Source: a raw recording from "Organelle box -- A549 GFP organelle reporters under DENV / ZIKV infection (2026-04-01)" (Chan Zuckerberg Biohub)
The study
Live human A549 lung adenocarcinoma cells, each well carrying one GFP-tagged organelle marker (SEC61B, TOMM20, EEA1 or CLTA), were imaged in 3D every 6 h on a spinning-disk confocal, in replicate wells left uninfected or infected with Dengue or Zika virus. The collection allows organelle appearance to be compared across these conditions over time.

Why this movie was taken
It is one of 17 uninfected control fields with the CLTA marker (wells D1 and D2; this is D2), a reference for the infected wells. Left: GFP-tagged CLTA, a marker for clathrin-coated vesicles, as a maximum projection that may not span the full cell depth, gamma 0.7, fixed contrast; the brightest parts can saturate. Right: label-free phase, one plane, reconstructed from brightfield. Scale 0.352 µm per pixel. Four frames, at 0, 6, 12 and 18 h after the first frame; in infected wells filming began a few hours after virus was added. Cells can move, divide or detach unseen between frames. Bleaching, drift and focus are uncorrected. The field was not chosen for any event and may be uneventful.

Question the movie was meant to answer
Without virus, how do the distribution and brightness of the CLTA signal, and the cells' shape, number and coverage, compare across the 18 h, and does anything change?

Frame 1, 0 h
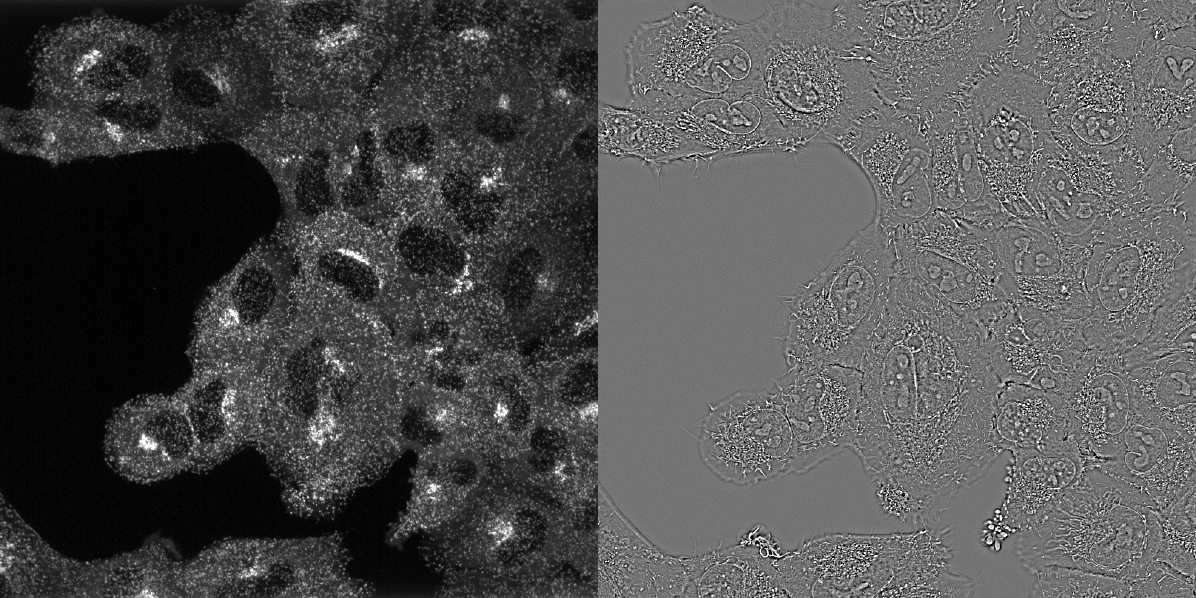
These A549 lung carcinoma cells carry GFP on clathrin light chain A, which joins clathrin heavy chain in the lattices that shape coated vesicles. From other work, clathrin coats pits at the plasma membrane, where they typically form and uncoat within about a minute or two, and also buds at the trans-Golgi network and endosomes. Frames 6 h apart therefore cannot follow single vesicles; they report where the clathrin pools sit. Dengue and Zika generally enter by clathrin-mediated endocytosis, so this virus-free field sets the baseline for trafficking, growth and spreading.

At the start the cells look healthy and well spread. CLTA forms fine puncta throughout each cell, probably largely surface pits and peripheral endosomes, plus a bright cluster beside most nuclei, probably trans-Golgi and nearby endosomal clathrin; in one cell it is drawn into an arc along the nucleus. The nuclei exclude the marker, and puncta over them probably lie on membrane above or below, merged by projection. Cells differ modestly in brightness. Phase shows nucleoli, granular cytoplasm and no obvious mitotic rounding. A large central cell appears to hold two nuclei with a line between them, either binucleate or two closely apposed daughters. The sheet is incomplete, its free edges bordering a large cell-free gap into which cells could spread.

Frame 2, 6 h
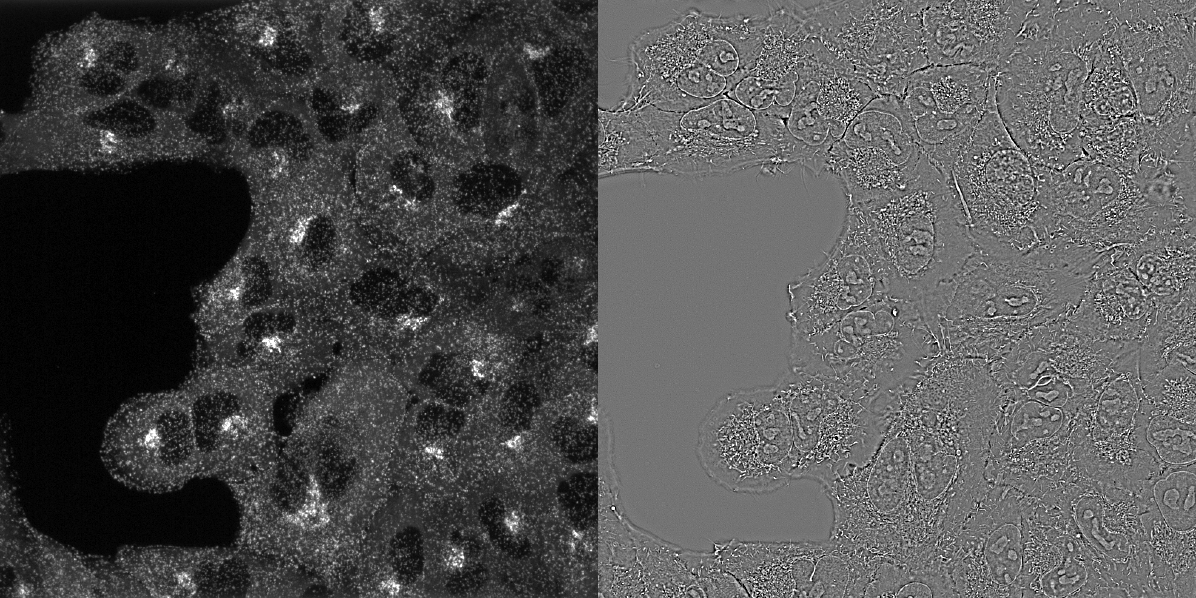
The sheet is closing its gap, as expected of healthy migrating cells: coverage rises from about 73% to 78% of the field. The channel below the large central cell has filled and the sheet now joins the cells beneath it, while the upper and right-hand edges have advanced only about 4 and 2 µm. Actin-driven spreading probably does most of this. Division may contribute: at the upper left, where one compact cell with a dark-rimmed nucleus lay, two smaller nuclei now sit side by side, each with its own faint CLTA cluster, but no division was caught. Closure is uneven: the two cells projecting into the gap barely moved, and a small opening has appeared beside the central cell, probably where it pulled away from a neighbour as it shifted.

That cell, if correctly matched, still carries two nuclei with one wedge of CLTA between and below them and no clear boundary, which favours the binucleate reading. Elsewhere CLTA keeps its puncta and compact juxtanuclear clusters, and the arc seen earlier is no longer evident. Puncta are roughly a tenth dimmer but no broader, so focus is an unlikely cause; bleaching or less clathrin per structure remains possible.

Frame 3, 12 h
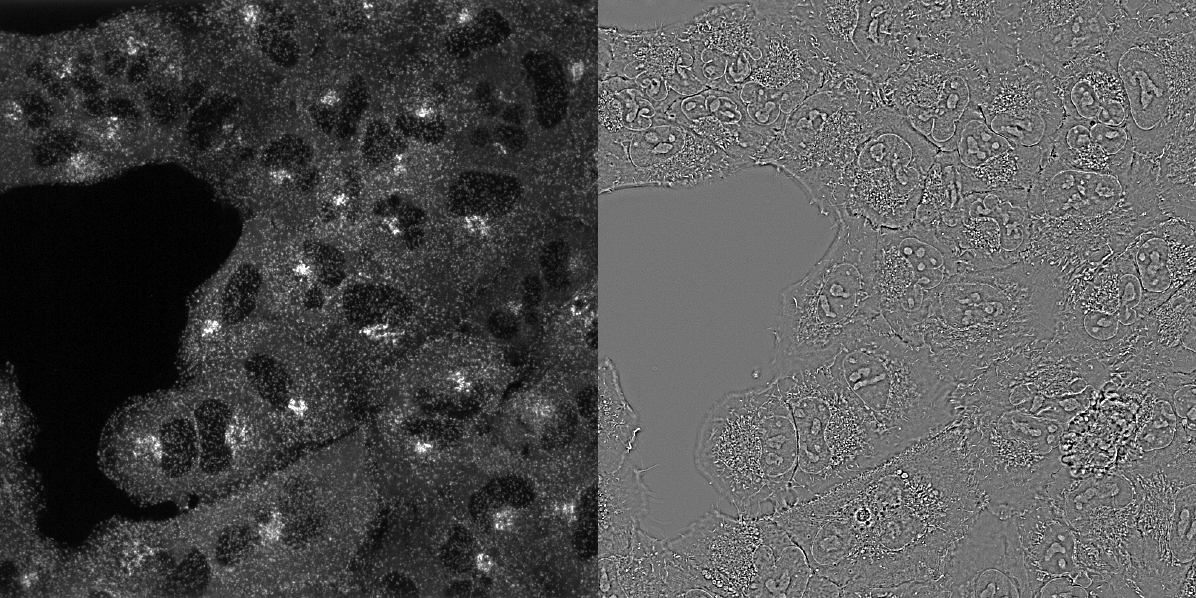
The sheet keeps closing its gap, most of all from below: the bay under the two projecting cells has narrowed to a slit as the sheet beneath them advanced. Another cell front has entered from the left, and cells filled the gap's upper corner by about as much, although the straight upper edge moved only about 3 µm. The opening beside the large central cell has closed, leaving a thin CLTA-poor seam where neighbours meet, so that separation was temporary. Spreading and cell rearrangement probably explain this. More small nuclei crowd the upper left, consistent with unseen division or inward migration.

The large cell, recognisable by its smooth, brighter CLTA field, has shifted downward. Its two nuclei now lie apart with one compact cluster between them, which strengthens the binucleate reading. A new vacuole about 5 µm across lies against that cluster, excluding CLTA, with smaller bodies nearby; it could be a swollen endolysosome or macropinosome.

The projecting pair keeps a CLTA-lined boundary between its nuclei and a cluster on each outer side. This mirror arrangement suggests sister cells, though neighbours could adopt it.

One coarsely textured, rounded body has appeared on the right in phase, perhaps a dying cell or one lying above the sheet; no matching bright CLTA body identifies it. Elsewhere, puncta and juxtanuclear clusters persist.

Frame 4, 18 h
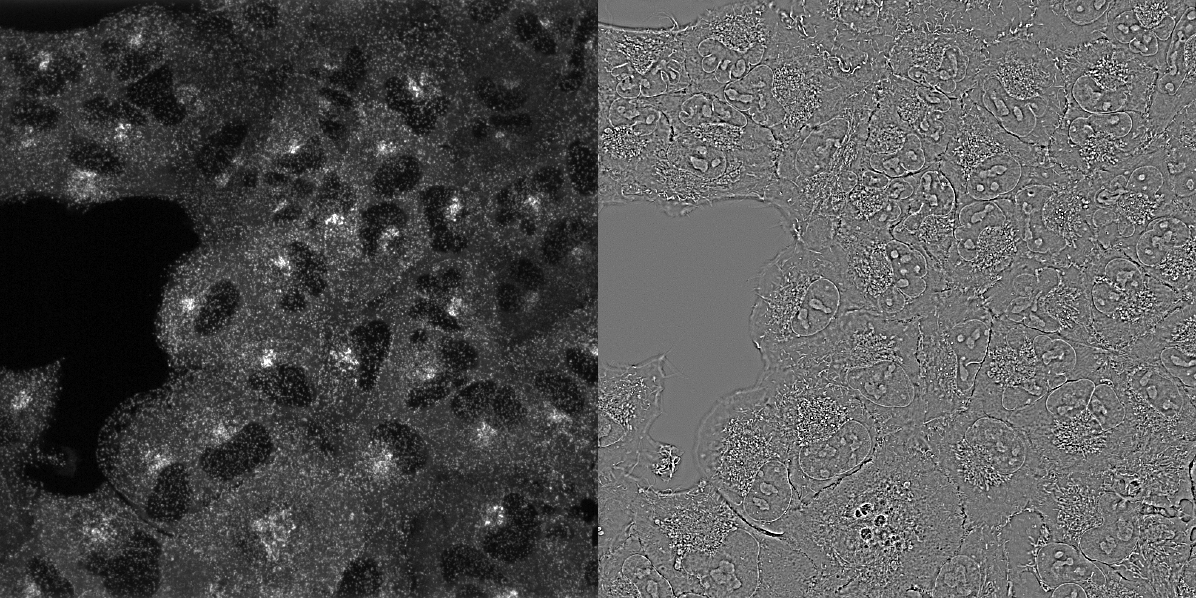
The sheet is still closing its gap, and the upper and right-hand margins now advance fastest, about 8 and 10 µm against 2–4 µm in each earlier interval. One margin cell shows this is migration as well as spreading: its nucleus moved with the edge, and its CLTA cluster lies on the gap side of the nucleus. In other cells the nucleus–Golgi axis aligns with migration (PMC8963884). The slit below the projecting pair has shut to a thin seam, while a cell from the left extends inward; the pair's own front stays put. The pair's nuclei have shifted apart and both clusters now lie toward the gap, so their mirror symmetry was temporary and cannot establish whether they are sisters.

The broad cell beneath them, probably the binucleate one, now holds several vacuoles of about 4 µm instead of one, among a looser CLTA cluster. They could be enlarged endolysosomes or macropinosomes, which these images cannot identify. The coarse rounded body is gone, through detachment or respreading; a small fragment now sits in the gap.

Some nuclei curve around their clusters. Across 18 h, without virus, coverage rises from about 73% to 89%, and puncta and juxtanuclear pools keep the same basic arrangement. The CLTA signal dims, however: puncta lose roughly 14% of their peak intensity and the brightest pixels about a quarter. Bleaching could contribute, so this need not be clathrin loss.

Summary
These A549 cells grow as an incomplete epithelial sheet and use clathrin for surface endocytosis and for trafficking at the trans-Golgi and endosomes. From other work, coated pits last about a minute and flatter plaques several minutes (PMC2731173), so the persistent arrangement here reflects renewed pools rather than lasting vesicles. At 0 h, CLTA formed puncta throughout each cell and a bright cluster beside most nuclei, probably trans-Golgi and nearby endosomal clathrin. By 6 h the sheet had closed the channel below the large central cell, while a small opening appeared beside that cell. By 12 h that opening had resealed, the bay under the two projecting cells had narrowed to a slit, and a vacuole had appeared in the large, apparently binucleate cell. By 18 h the slit was a seam, the upper and right-hand margins had advanced faster than before, and the main gap had lost about 60% of its area. Migration and spreading probably did most of this. More crowded nuclei suggest unseen division, though inward migration could contribute. Both CLTA pools persisted while dimming.

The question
The movie answers this largely. Distribution is clear: all four frames show puncta plus juxtanuclear clusters, although cluster shape varies between cells and times. Coverage rises steadily, about 73, 78, 84 and 89% of the field, unevenly along the gap's edges. Nuclei become more numerous, most visibly at 12 and 18 h, but much of that accompanies the larger covered area; no division was caught and cells cross the field's borders. Most cells stay flat; one edge cell bears blebs at 0 h and one coarse rounded body appears only at 12 h. Brightness falls: by 18 h puncta have lost roughly 14% of their peak and the brightest pixels about a quarter. Three other uninfected fields, from this well and another, lose 10–15% and 20–26%. Puncta do not broaden, so focus is an unlikely cause. Bleaching may contribute, but the typical cell signal does not fall in every field, so redistribution or changing cell thickness is also possible. Infected wells should be compared against this decline rather than against a constant signal.

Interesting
1. One broad cell, probably the binucleate one, gains a vacuole about 5 µm across beside its CLTA cluster at 12 h and several of about 4 µm by 18 h, as the cluster loosens. They could be swollen endolysosomes or macropinosomes in a stressed cell. Their presence is fairly certain, the cell match probable, their identity unknown. Test with LAMP1 staining and dextran uptake. They matter because similar vacuoles in infected wells might be blamed on virus.

2. A cell on the right-hand margin, if correctly matched, keeps its CLTA cluster on the gap side of its nucleus in all four frames, and the inner cell of the projecting pair moves its cluster to that side by 18 h. This could mean the Golgi faces the direction of migration. Confidence is moderate for these cells and low as a rule. Test with a Golgi marker, 10-minute imaging and Cdc42 inhibition.

3. Several nuclei curve around CLTA clusters, clearest at 18 h. The centrosome–Golgi region may indent the nucleus, or lobed nuclei may simply house it. The association is moderately certain, the cause unknown. Test with lamin and pericentrin staining and microtubule depolymerisation.

